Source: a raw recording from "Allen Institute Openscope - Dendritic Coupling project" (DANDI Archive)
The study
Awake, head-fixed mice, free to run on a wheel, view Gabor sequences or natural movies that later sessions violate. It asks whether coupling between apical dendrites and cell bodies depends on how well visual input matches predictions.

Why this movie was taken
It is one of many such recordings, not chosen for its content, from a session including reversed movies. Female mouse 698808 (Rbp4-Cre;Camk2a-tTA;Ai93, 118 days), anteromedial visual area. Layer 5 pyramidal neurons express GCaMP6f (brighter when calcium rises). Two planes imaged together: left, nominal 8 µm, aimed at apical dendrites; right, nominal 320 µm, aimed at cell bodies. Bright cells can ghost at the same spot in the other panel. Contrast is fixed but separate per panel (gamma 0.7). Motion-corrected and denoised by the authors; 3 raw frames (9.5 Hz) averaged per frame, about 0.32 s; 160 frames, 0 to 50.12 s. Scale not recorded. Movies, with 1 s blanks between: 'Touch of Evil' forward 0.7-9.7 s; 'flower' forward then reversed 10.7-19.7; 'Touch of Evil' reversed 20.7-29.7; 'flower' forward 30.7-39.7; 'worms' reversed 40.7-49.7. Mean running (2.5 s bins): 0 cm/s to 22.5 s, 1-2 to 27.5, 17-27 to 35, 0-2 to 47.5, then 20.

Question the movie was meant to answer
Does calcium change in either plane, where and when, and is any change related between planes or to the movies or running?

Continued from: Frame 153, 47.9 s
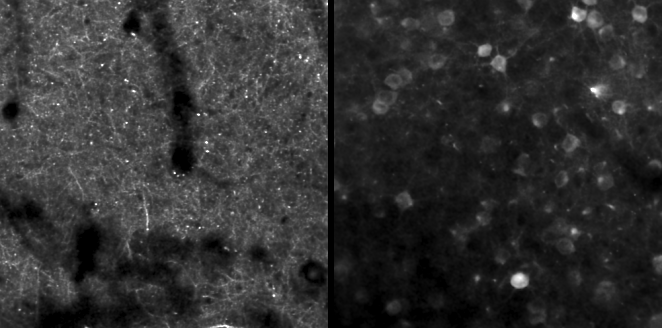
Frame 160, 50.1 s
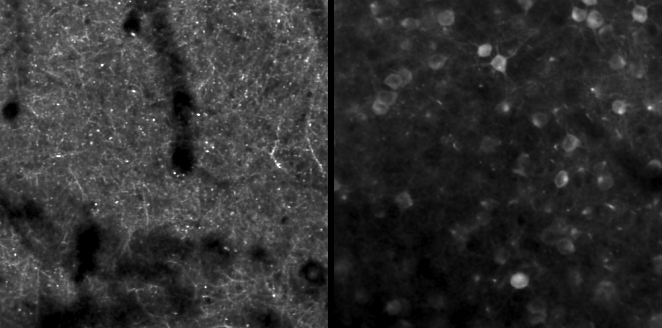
Layer 5 neurons finish one shared burst and pass activity on, partly to cells that fired before. At 48.2 s the soma with radiating neurites in the upper pair peaks, together with the straight tuft branch near the lower vessels, the process at the lower edge and the dim soma lying directly below the straight branch. Both processes fade sharply by 48.5 s, as does the dim soma, matching the branch's time course far better than the distant upper cell, which declines until 49.5 s and begins to rise again. A round soma beneath a line-shaped branch does not fit ghosting, so this is a good candidate pair, seen once. The soma with the bright side patch clears steadily after a last peak at 47.9 s, while the oval soma rises again from 49.2 s, peaks at 49.5 s and falls, probably after a short burst. The lower soma dims only slowly.

Two tuft processes near the field edge light up at 49.8 s and strengthen at 50.1 s, as the oval soma declines well to their side. A small deep spot near one process climbs from 49.5 s, a loose candidate that could be ghosting. 'Worms' ended at 49.7 s during fast running, so film offset, movement or ongoing activity could contribute. Across this recording, sparse activity shows several tuft-soma coincidences, strongest at 43.5-44.1 s, but no proven pair or consistent film or running effect.

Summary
Layer 5 pyramidal neurons send apical tufts to the cortical surface, where feedback input can drive dendritic spikes and somatic spikes can travel back. Here, GCaMP6f shows sparse, rotating activity: a few somata burst, mostly clear calcium over about a second and give way to others, while most stay near baseline. Some return repeatedly: the oval soma fires at 25.5, 31.5, 35.9, 37.8-40.3, 42.2 and 49.5 s. Tuft branches mostly flash for a frame or two. Strong somatic bursts occur from the start (4.4, 7.6, 8.5, 14.8 s), and a multi-branch tuft event at 2.2 s repeats at 32.8 and 33.4 s, each time with a blurred deep glow among its branches. Several somata rise together at 24.3-24.9 s, and another multi-branch event lasts less than a second at 27.4 s. At 43.5-44.1 s, many tuft branches and a lower soma, both silent until then, rise together; the branches fade by 44.4 s, but the soma stays raised to the end. In the touching upper pair, one cell bursts at 24.9, 27.7 and 43.8 s, its partner at 33.7 and 48.2 s.

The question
The movie answers partly. Calcium clearly changes in both planes, in small subsets of somata and in scattered tuft branches. The strongest relation between planes is at 43.5-44.1 s, when branches overlapping the lower soma laterally rise with it; only the round glow at its position looks like a ghost. Other candidates are the recurring arbor with the blurred glow (2.2, 32.8, 33.4 s), a beaded cluster over one soma (42.6, 46.0 s), a straight branch over a dim soma (48.2 s) and a long process active with the oval soma (38.1-42.6 s). No trunk is visible, so no pair is proven, and many events lack partners. Films and running show no consistent effect. Large events occur both while running (32.8 s) and nearly still (43.5 s), and the opening of 'flower', shown twice, did not evoke a matching pattern of cells. Somatic events were somewhat more frequent during fast running, but that rests on one full bout. In primary visual cortex, neither visual stimulation nor locomotion changed tuft-soma coupling (PMC6974354). So few presentations cannot separate film content, arousal and ongoing activity, or test prediction.

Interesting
1. The lower soma's calcium falls fast with its candidate tuft, then levels off at about 30% of its peak until 46.3 s and stays raised for seconds. Sparse firing may continue without tuft spikes; in other work about 40% of somatic events faded before reaching the tuft (PMC6974354). The plateau is clear; its cause is uncertain. Cell-attached recording during imaging would count the spikes.

2. Tuft calcium takes two forms: single-stretch flashes (7.6, 22.4, 35.0 s) and multi-branch events (2.2, 27.4, 32.8, 43.8 s). This could separate local dendritic spikes from whole-tuft events. However, single-neuron imaging found only about 3% of tuft events confined to one branch (PMC6974354), so many flashes may be the visible piece of a larger event, or axons. I am moderately sure of the pattern and unsure of its mechanism. Sparse labelling, with fast volumetric imaging of whole tufts, would test it.

3. Touching somata in the upper pair follow different time courses: one reaches the display limit at 33.7 s while the other is fading, and the order reverses at 43.8 s. They may receive different inputs or belong to different projection types. I am fairly sure of the difference, but not of its cause. Repeated films with retrograde tracing would test this.

